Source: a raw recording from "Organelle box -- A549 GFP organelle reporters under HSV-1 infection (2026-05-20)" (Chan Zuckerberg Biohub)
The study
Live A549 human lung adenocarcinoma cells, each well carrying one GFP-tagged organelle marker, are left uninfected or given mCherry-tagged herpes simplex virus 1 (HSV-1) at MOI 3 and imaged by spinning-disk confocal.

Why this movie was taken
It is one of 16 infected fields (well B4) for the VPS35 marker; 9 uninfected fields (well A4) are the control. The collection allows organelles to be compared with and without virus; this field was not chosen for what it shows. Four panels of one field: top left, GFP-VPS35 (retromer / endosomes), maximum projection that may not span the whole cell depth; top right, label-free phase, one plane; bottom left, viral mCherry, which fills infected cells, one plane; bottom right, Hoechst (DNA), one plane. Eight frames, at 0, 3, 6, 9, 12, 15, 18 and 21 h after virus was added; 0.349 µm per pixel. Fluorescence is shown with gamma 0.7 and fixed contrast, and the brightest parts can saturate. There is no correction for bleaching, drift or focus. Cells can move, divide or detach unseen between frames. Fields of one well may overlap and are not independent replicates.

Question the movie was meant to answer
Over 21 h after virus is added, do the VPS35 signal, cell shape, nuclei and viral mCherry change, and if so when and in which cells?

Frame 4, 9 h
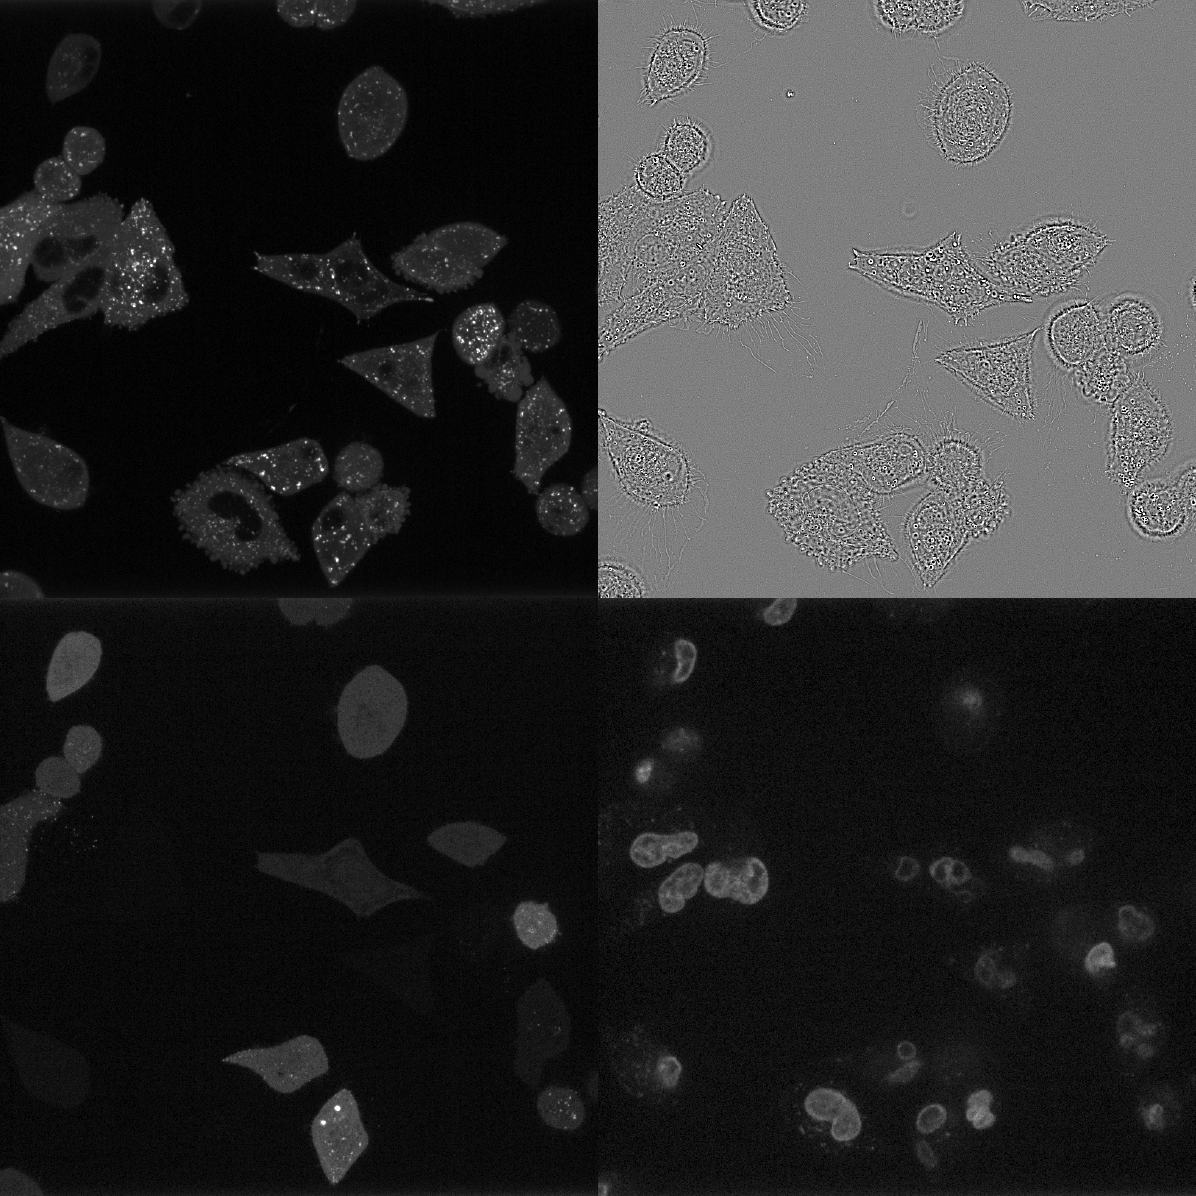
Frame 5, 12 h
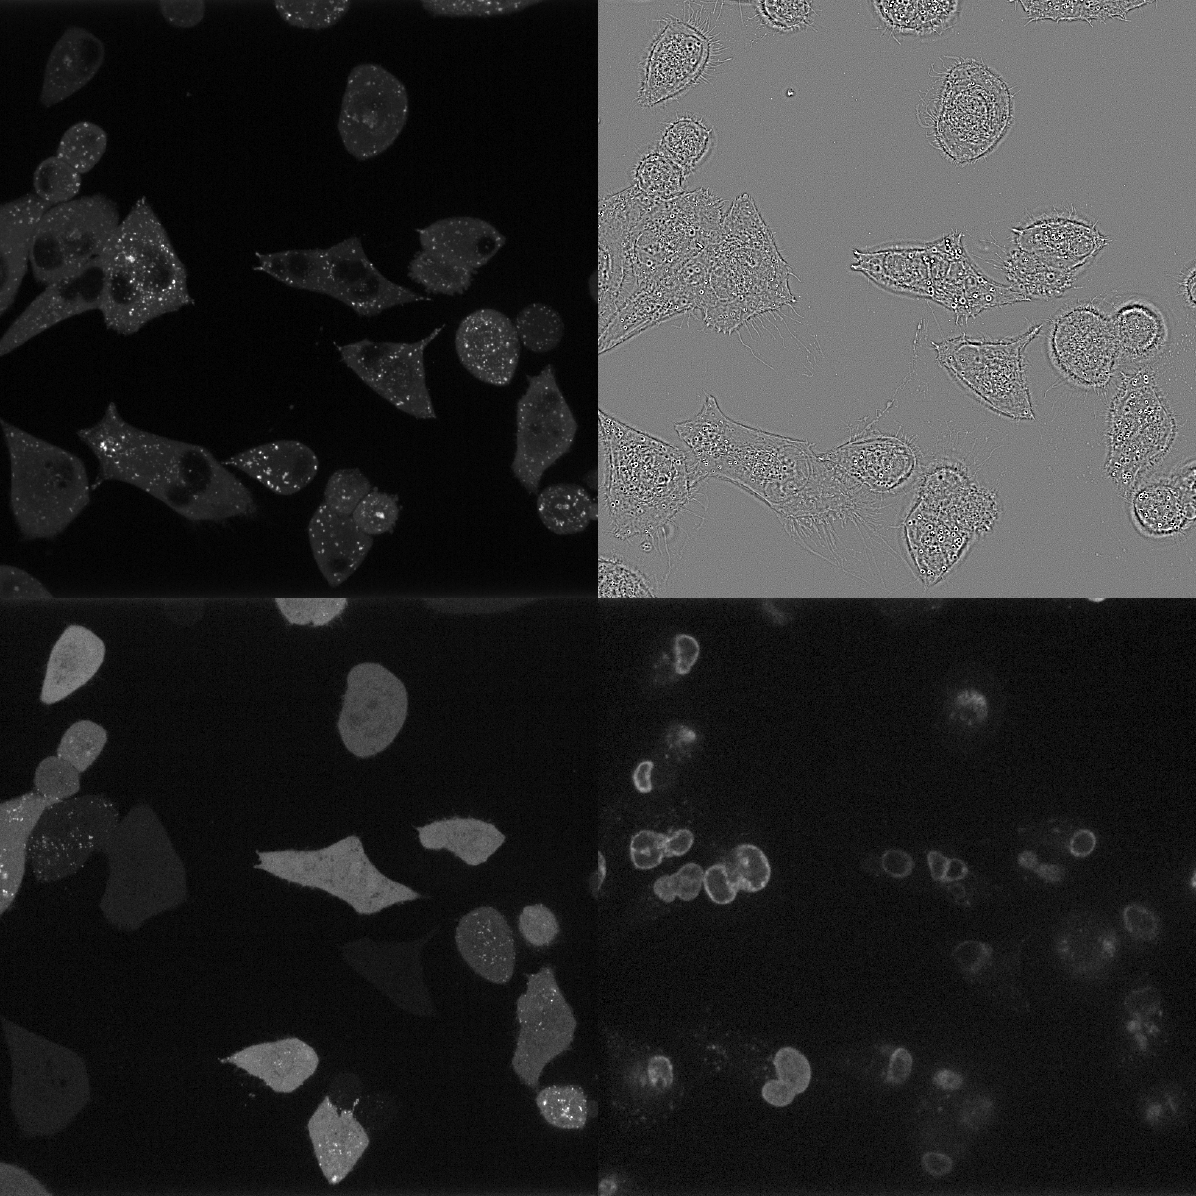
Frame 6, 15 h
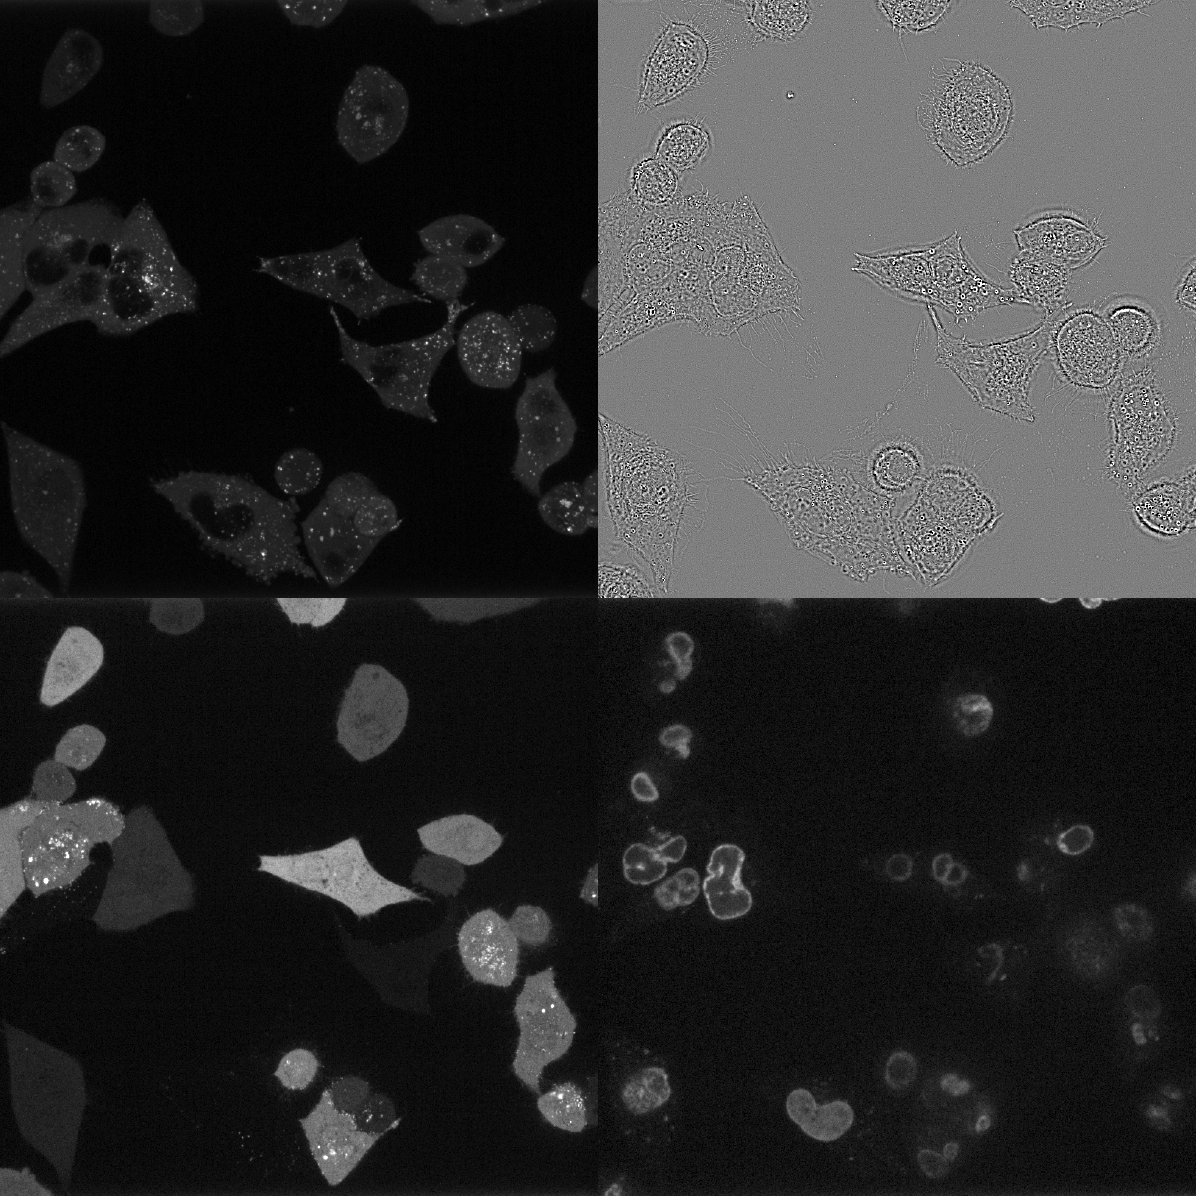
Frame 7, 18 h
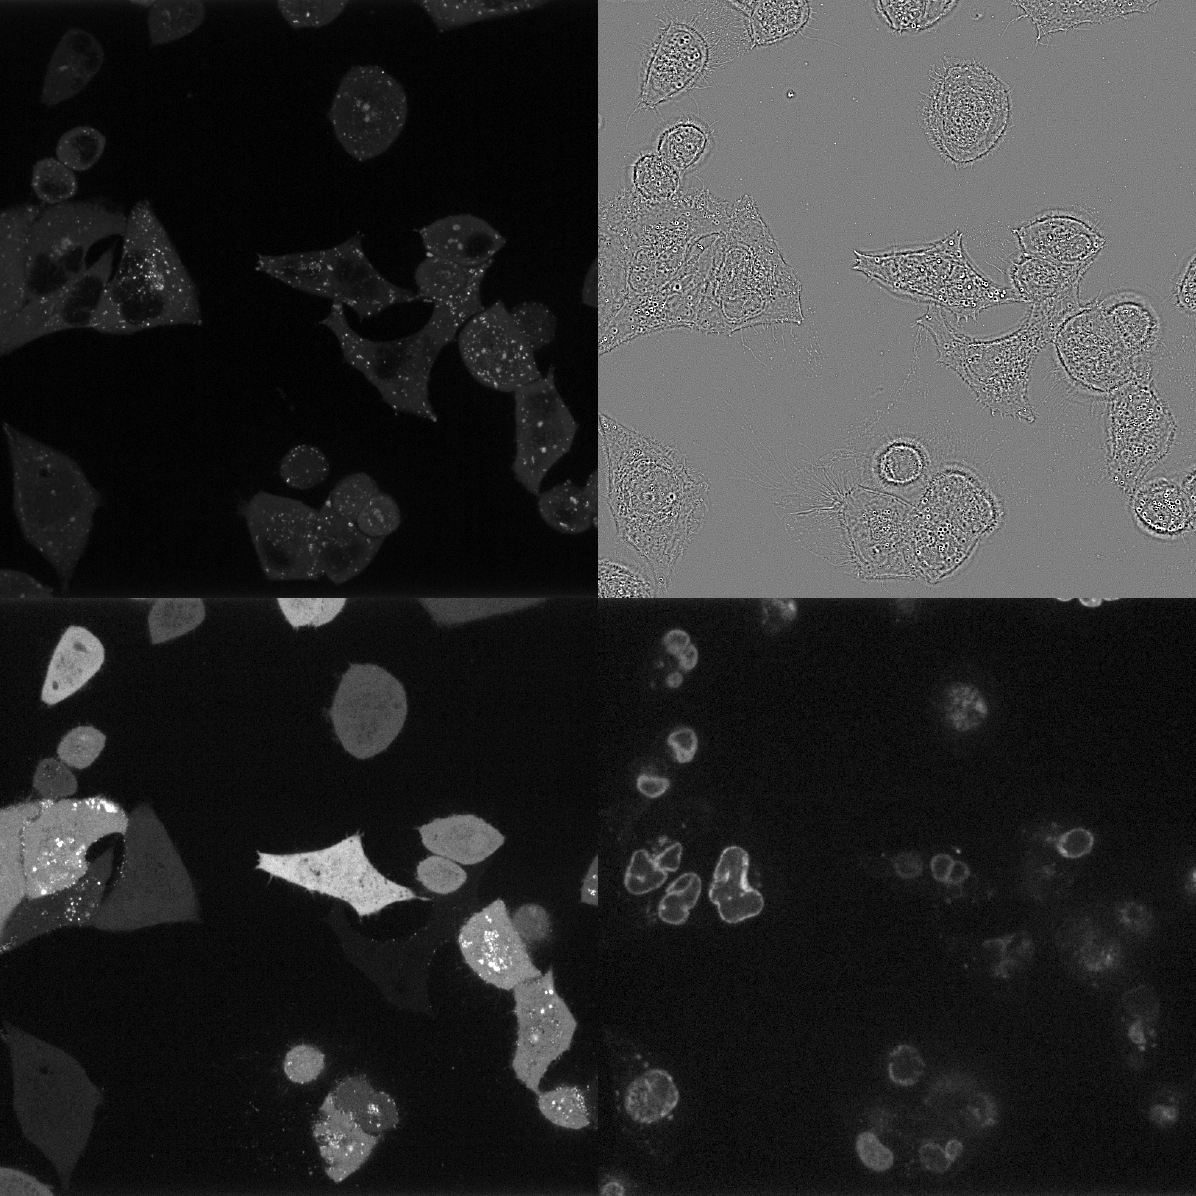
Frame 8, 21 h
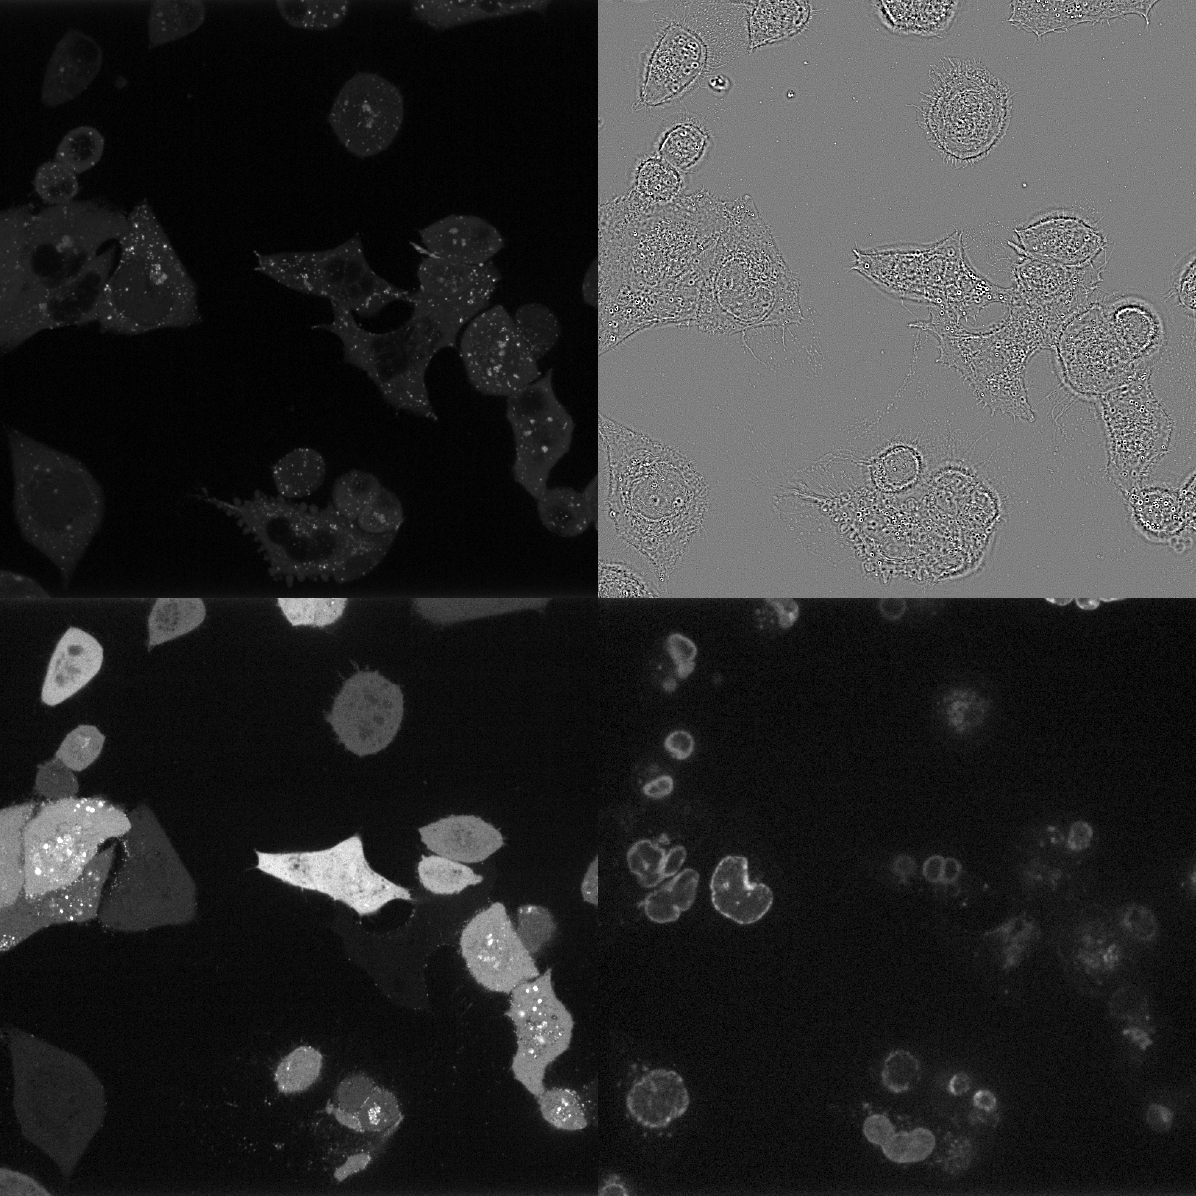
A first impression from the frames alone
Nuclei remodel extensively while viral reporter output stays low and flat. Frames: the right-hand cell gains weak mCherry by 12 h and then barely changes. Its nucleus nevertheless goes from a pinched oval to a peanut shape and then to a broad, notched, sharply rimmed form with a dim interior by 21 h. The lower-left cell also stays weak while its rimmed nucleus enlarges. Established: HSV-1 replication compartments displace host chromatin to the nuclear margin. Inference: viral DNA replication may proceed while reporter expression or accumulation is limited, for example by a late block, host shutoff acting on the reporter, or rapid reporter loss. Cell thickness is a weaker explanation, because a thin cell would look dim in one plane from the start but would not explain why its signal plateaus while neighbours rise.

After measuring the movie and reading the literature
Dim herpes-infected cells can fully remodel their nuclei
In four of the eight dimly reporting cells that could be measured 18-21 hours after herpes virus was added, DNA was pushed to the edge of the nucleus as strongly as in bright cells, which fits ordinary cell-to-cell variation in reporter level rather than a special block.

When HSV-1 replicates its DNA, replication compartments fill the nucleus and press host chromatin to its edge; in Hoechst this is a bright ring with a dim centre (PMC6832731). The first reader saw this in cells whose viral mCherry stayed weak and suggested replication with blocked or lost reporter. The tests that would decide this, viral DNA or ICP8, a late protein and mCherry z-stacks, cannot be run here, so cause is untested.

The seen part holds with two corrections. In the right-hand cell mCherry goes 3, 31, 69, 75, 71 from 9 to 21 h: it doubled after 12 h and is flat only from 15 h. Its smooth nucleus becomes pinched, lobed, then notched and rimmed, with rim/centre 2.1. The lower-left cell plateaus at about 39 with rim/centre 1.9; its nucleus's growth is partly a return to focus after the cell rounded, ending about 1.6 times its 0-3 h area. The stretched cell reaches 735.

At 18-21 h, 4 of the 8 measurable dim cells in four infected fields exceed a rim/centre of 1.4, against 2 of 74 nucleus-timepoints in two uninfected fields. Two are in this field and two in B_4_10. Two more look rimmed but score about 1.2; one is unrimmed and one unreadable. At 15 h the picture is different: 2 of 10 dim versus 18 of 26 bright nuclei are rimmed, and the rim tracks reporter (rho 0.65). So reporter and rim are partly coupled, and the exceptions are a few late cells from one well. Only focused nuclei are counted, which may favour flat, dim cells.

A flat reporter does not mark a special block. The brighter round cell is flat from 15 h, and 9 of 19 cells sampled elsewhere rise by 8% or less after 15 h, at levels of 100-340. The right cell is also broad and late: multiplied by footprint, its signal is within about a quarter of the round cell's, though sevenfold below the stretched cell's. One plane cannot give total reporter.

The best account (inference) is variation in reporter output alongside ordinary margination. The nearest work is PMC5161387: mCherry HSV-1 cells mostly keep their brightness rank, and dim cells replicate fewer genomes but do replicate them. Low-reporter cells can also hold nuclear capsids without mature virus (PMC12153267). What is left as new is only the live pairing of rim and reporter in a handful of A549 cells. The record has no paper and names no promoter, so 'late block' cannot be judged. A true uncoupling is possible but unlikely.

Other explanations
1) A specific late block, host shutoff or rapid reporter loss in dim cells (about 8%). For: flat signal for 6 h with a full rim. Against: brighter cells plateau too (9 of 19 sampled), dim signals do not decline. Not testable: the promoter class is not stated.
2) Late infection seen before full accumulation (a component, not exclusive of the best explanation). For: right cell's onset lags the earliest cells by about 3-6 h; a B_4_10 nucleus had rim 2.94 at 12 h with mCherry 23, rising to 73 at 15 h. It also fits dim cells being less rimmed at 15 h. Against: the right and lower-left cells are flat from 15 h.
3) Cell thickness or focal plane alone (about 7%). Dim level is uniform over the cell and one confocal plane reports roughly concentration, but volume-integrated mCherry, the reader's own refuter, cannot be measured.
4) Rim from focus, bleaching or stress without infection (<5%). Control fields imaged the same way show 2 of 74. Focus does explain the small lower-left nucleus at 6-12 h.

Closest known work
NEAREST: PMC5161387 (opened): mCherry HSV-1 (CMV promoter); most cells keep their relative fluorescence rank through the infection; low-fluorescence cells replicate fewer incoming genomes, yet replicate them; mCherry correlates with a late-gene fusion. Same: dim but replicating cells. Differs: Vero and fibroblasts, higher MOI, no chromatin-rim measurement in the passages read. What is left as new is only a live pairing of Hoechst rim and reporter level in A549, in a handful of cells.
PMC12153267 (opened): Venus-Us11 HSV-1; low-level subpopulation f3 has nuclear capsids, mostly B, and barely any enveloped cytoplasmic virions. Same: nuclear viral activity at low reporter. Differs: sorted cells, EM, late-protein reporter.
PMC6832731 (opened): chromatin margination in step with replication compartment growth; nuclear enlargement at 12-16 h in Vero. Same phenotype; no comparison with reporter level in the passages read.
PMC6570482 (opened): viral expression in highly infected cells ranges 1% to >30%; cells aborted early lack replication compartments.
PMC5671993 (opened): variation in expression onset and replication compartment size.
PMC10374626, PMC7948757, PMC5676043: opened; single-cell infection states, staging, host-state variation. PMC10901367: opened with search words, no match.
Abstract only: PMC5378911, PMC5473834, PMC8673650, PMC13757682.

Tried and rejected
Against or limiting my reading: (a) at 15 h dim cells are rimmed in 2 of 10, bright in 18 of 26, so the claim is narrowed to 18-21 h; (b) rim and mCherry correlate positively (rho up to 0.65); (c) with a cutoff of 1.6, dim cells are 3 of 6 (18 h) and 4 of 6 (21 h), uninfected 0 of 74; with 1.3, uninfected are 5 of 74; (d) 1 of 8 dim cells is clearly unrimmed and 1 unreadable; (e) the very dim triangular cell in this field (mCherry about 17, flat 12-21 h) had no nucleus measurable by the script, so it neither supports nor refutes; (f) the 7-fold gap to the stretched cell is not explained by footprint.
The first rim index (wide masks) missed visible rims and was replaced by a tighter mask; that mask still scores two visibly rimmed nuclei at about 1.2, so it under-counts. General nuclear enlargement is not supported: median area in infected fields 218 µm² at 0 h, 148 at 12 h, 187 at 21 h; controls 213-251.
Could the raw-data treatment produce it? Both channels used are single planes, not the GFP projection. Gamma was undone, sampled regions of the key cells were unsaturated, and bleaching cannot explain a plateau while the stretched cell rises in the same frames. A single plane can misstate total mCherry and nuclear area; only focused nuclei enter the counts, a selection that favours flat cells, which may also be dimmer. Whether rims precede reporter is unresolved at 3 h spacing.

